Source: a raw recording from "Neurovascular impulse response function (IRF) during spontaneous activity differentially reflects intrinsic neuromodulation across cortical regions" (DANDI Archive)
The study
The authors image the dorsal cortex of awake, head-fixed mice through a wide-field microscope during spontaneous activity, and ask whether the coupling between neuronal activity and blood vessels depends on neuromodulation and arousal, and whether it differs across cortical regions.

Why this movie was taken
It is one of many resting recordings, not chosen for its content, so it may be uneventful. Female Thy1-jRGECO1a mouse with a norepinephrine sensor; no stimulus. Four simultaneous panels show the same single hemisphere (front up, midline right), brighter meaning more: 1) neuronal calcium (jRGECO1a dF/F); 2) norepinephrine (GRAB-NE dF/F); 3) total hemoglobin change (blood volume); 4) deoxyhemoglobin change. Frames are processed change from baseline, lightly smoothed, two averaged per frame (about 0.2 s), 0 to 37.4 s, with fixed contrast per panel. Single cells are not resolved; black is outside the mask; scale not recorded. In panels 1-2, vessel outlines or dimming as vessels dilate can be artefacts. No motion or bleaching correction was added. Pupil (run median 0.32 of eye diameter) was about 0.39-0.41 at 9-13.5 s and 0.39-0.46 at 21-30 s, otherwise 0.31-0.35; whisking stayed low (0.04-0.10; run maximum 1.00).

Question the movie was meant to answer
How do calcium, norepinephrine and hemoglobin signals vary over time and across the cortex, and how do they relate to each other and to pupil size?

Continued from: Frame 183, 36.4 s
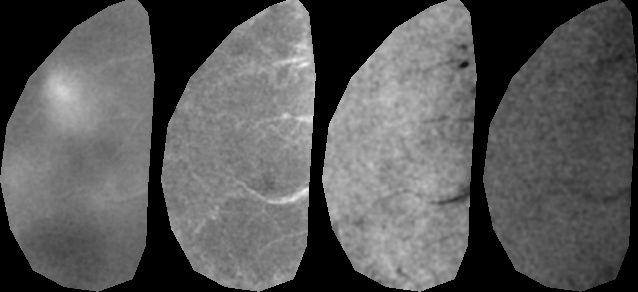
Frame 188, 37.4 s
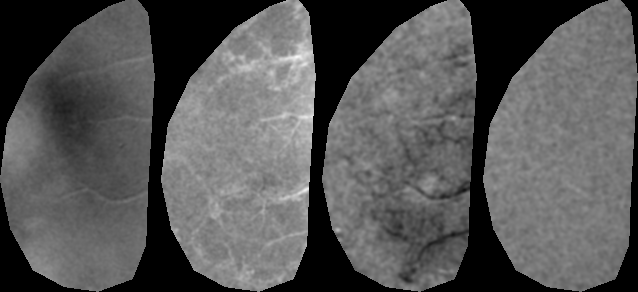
Pyramidal neurons in the formerly active anterolateral cortex fall silent as oxygenated blood drains from the hemisphere. Their flare fades by 36.8 s while a quiet patch deepens in central cortex. The silence then extends anterolaterally and is deepest at the old flare site by 37.4 s, beside a brief lateral-edge flare at 37.2 s. Deoxyhemoglobin only returns to near baseline and does so evenly, so absorption cannot carve out this patch and another regional down state is probable.

A modest patch of higher blood volume stays over the flare site at 36.8-37.0 s, fitting local coupling about 1 s after firing. It is soon outweighed as blood volume falls steeply from 37.2 s, most in medial posterior cortex and its veins. Deoxyhemoglobin climbs from low to near baseline and venous washout contrast fades, so the loss is mainly oxyhemoglobin.

GRAB-NE brightens in tissue and along vessel networks by 37.4 s. With the pupil small, falling absorption probably dominates, though norepinephrine-driven constriction cannot be excluded.

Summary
In this cortex, local neuronal firing and hemisphere-wide vascular changes compete to set blood supply. At low arousal (small pupil), oxygenated blood surged over the whole hemisphere, peaking near 3.4 (only back to about baseline), 7.8, 16.4, 32.0 and 34.6 s. Tissue deoxyhemoglobin fell first, and the midline-draining veins usually cleared later. Anterolateral or lateral calcium flares preceded some surges, but the surges spread far beyond them.

When the pupil dilated (about 9-13.5 and 21-30 s), pyramidal neurons burst repeatedly in a band from anterolateral to medial central cortex, and the band filled with blood about 1 s later. This was clearest after the 20.2 s burst, with blood concentrated over the burst site at 21.2 s. Posterior cortex was sometimes depleted meanwhile, but a hemisphere-wide surge at 26.4-26.6 s interrupted that pattern.

Both arousal periods ended with anterolateral silence and rising deoxyhemoglobin (13.8-14.8 s; 29.4-31.2 s, the deepest depletion). Similar silences occurred at low arousal (5.4-5.8 and 37.4 s).

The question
The movie answers partly. Calcium was regional, whereas hemoglobin was largely global, with local coupling superimposed at a lag of 1.0-1.6 s. Coupling was strongest in medial central cortex while the pupil was dilated (21.2 s), but the same region responded weakly at 28.8 s and lost most blood at low arousal. At 31.8 s blood flooded even the quiet anterolateral cortex.

GRAB-NE mostly mirrored total hemoglobin without delay (correlation -0.81), darkening in artery-shaped patterns at 31.8 s, so absorption contributes heavily. Once the part that scales with total hemoglobin is set aside, the remaining signal follows the pupil closely (correlation 0.91; 0.53 before), standing about 1% higher in the first dilation and 1.5% higher in the second than at the start. Another recording of this mouse shows the same relation (0.76). Norepinephrine therefore probably rose with arousal, while total hemoglobin itself did not follow the pupil. This does not show that norepinephrine controls the vessels, and two dilations are few. Broad calcium dips also need care: mean calcium falls as deoxyhemoglobin rises (correlation -0.72), and deoxyhemoglobin absorbs the red light by which jRGECO1a is read (580-640 nm in a comparable system, PMC11177117).

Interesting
1. Anterolateral neurons repeatedly fall silent while nearby or lateral neurons stay active or flare (13.6-13.8, 31.2, 37.4 s). This could be a local down state in a drowsy animal; in other mice, slow blood-volume oscillations grow during NREM sleep (PMC7758068). I am moderately confident the patches are neural, because deoxyhemoglobin was nearly even across the cortex while they were sharply local. Laminar recordings with EEG would test it.

2. Several strong medial bursts coincide with abrupt blood loss, especially from veins (9.2, 20.2 s, and less so 24.4 s), though similar drops also come without a strong burst (17.6, 33.4 s). Body movement or straining could change venous pressure. Vessel edges sway at about 0.7 Hz throughout and not more at the bursts, which argues against a special brain shift. Body video, abdominal muscle recording and motion-corrected vessel imaging would separate these.

3. Deoxyhemoglobin climbs to its deepest peak at 31.0-31.2 s, after arousal ends and before the refill, while total hemoglobin barely changes. Flow may have undershot demand, or breathing may have slowed; breathing can change cortical oxygenation in awake mice (PMC6893036). The rise is clear, but its cause is a guess. Laser-speckle flow, tissue oxygen and respiration recordings, together with noradrenergic blockade, would test whether norepinephrine withdrawal triggers the refill.

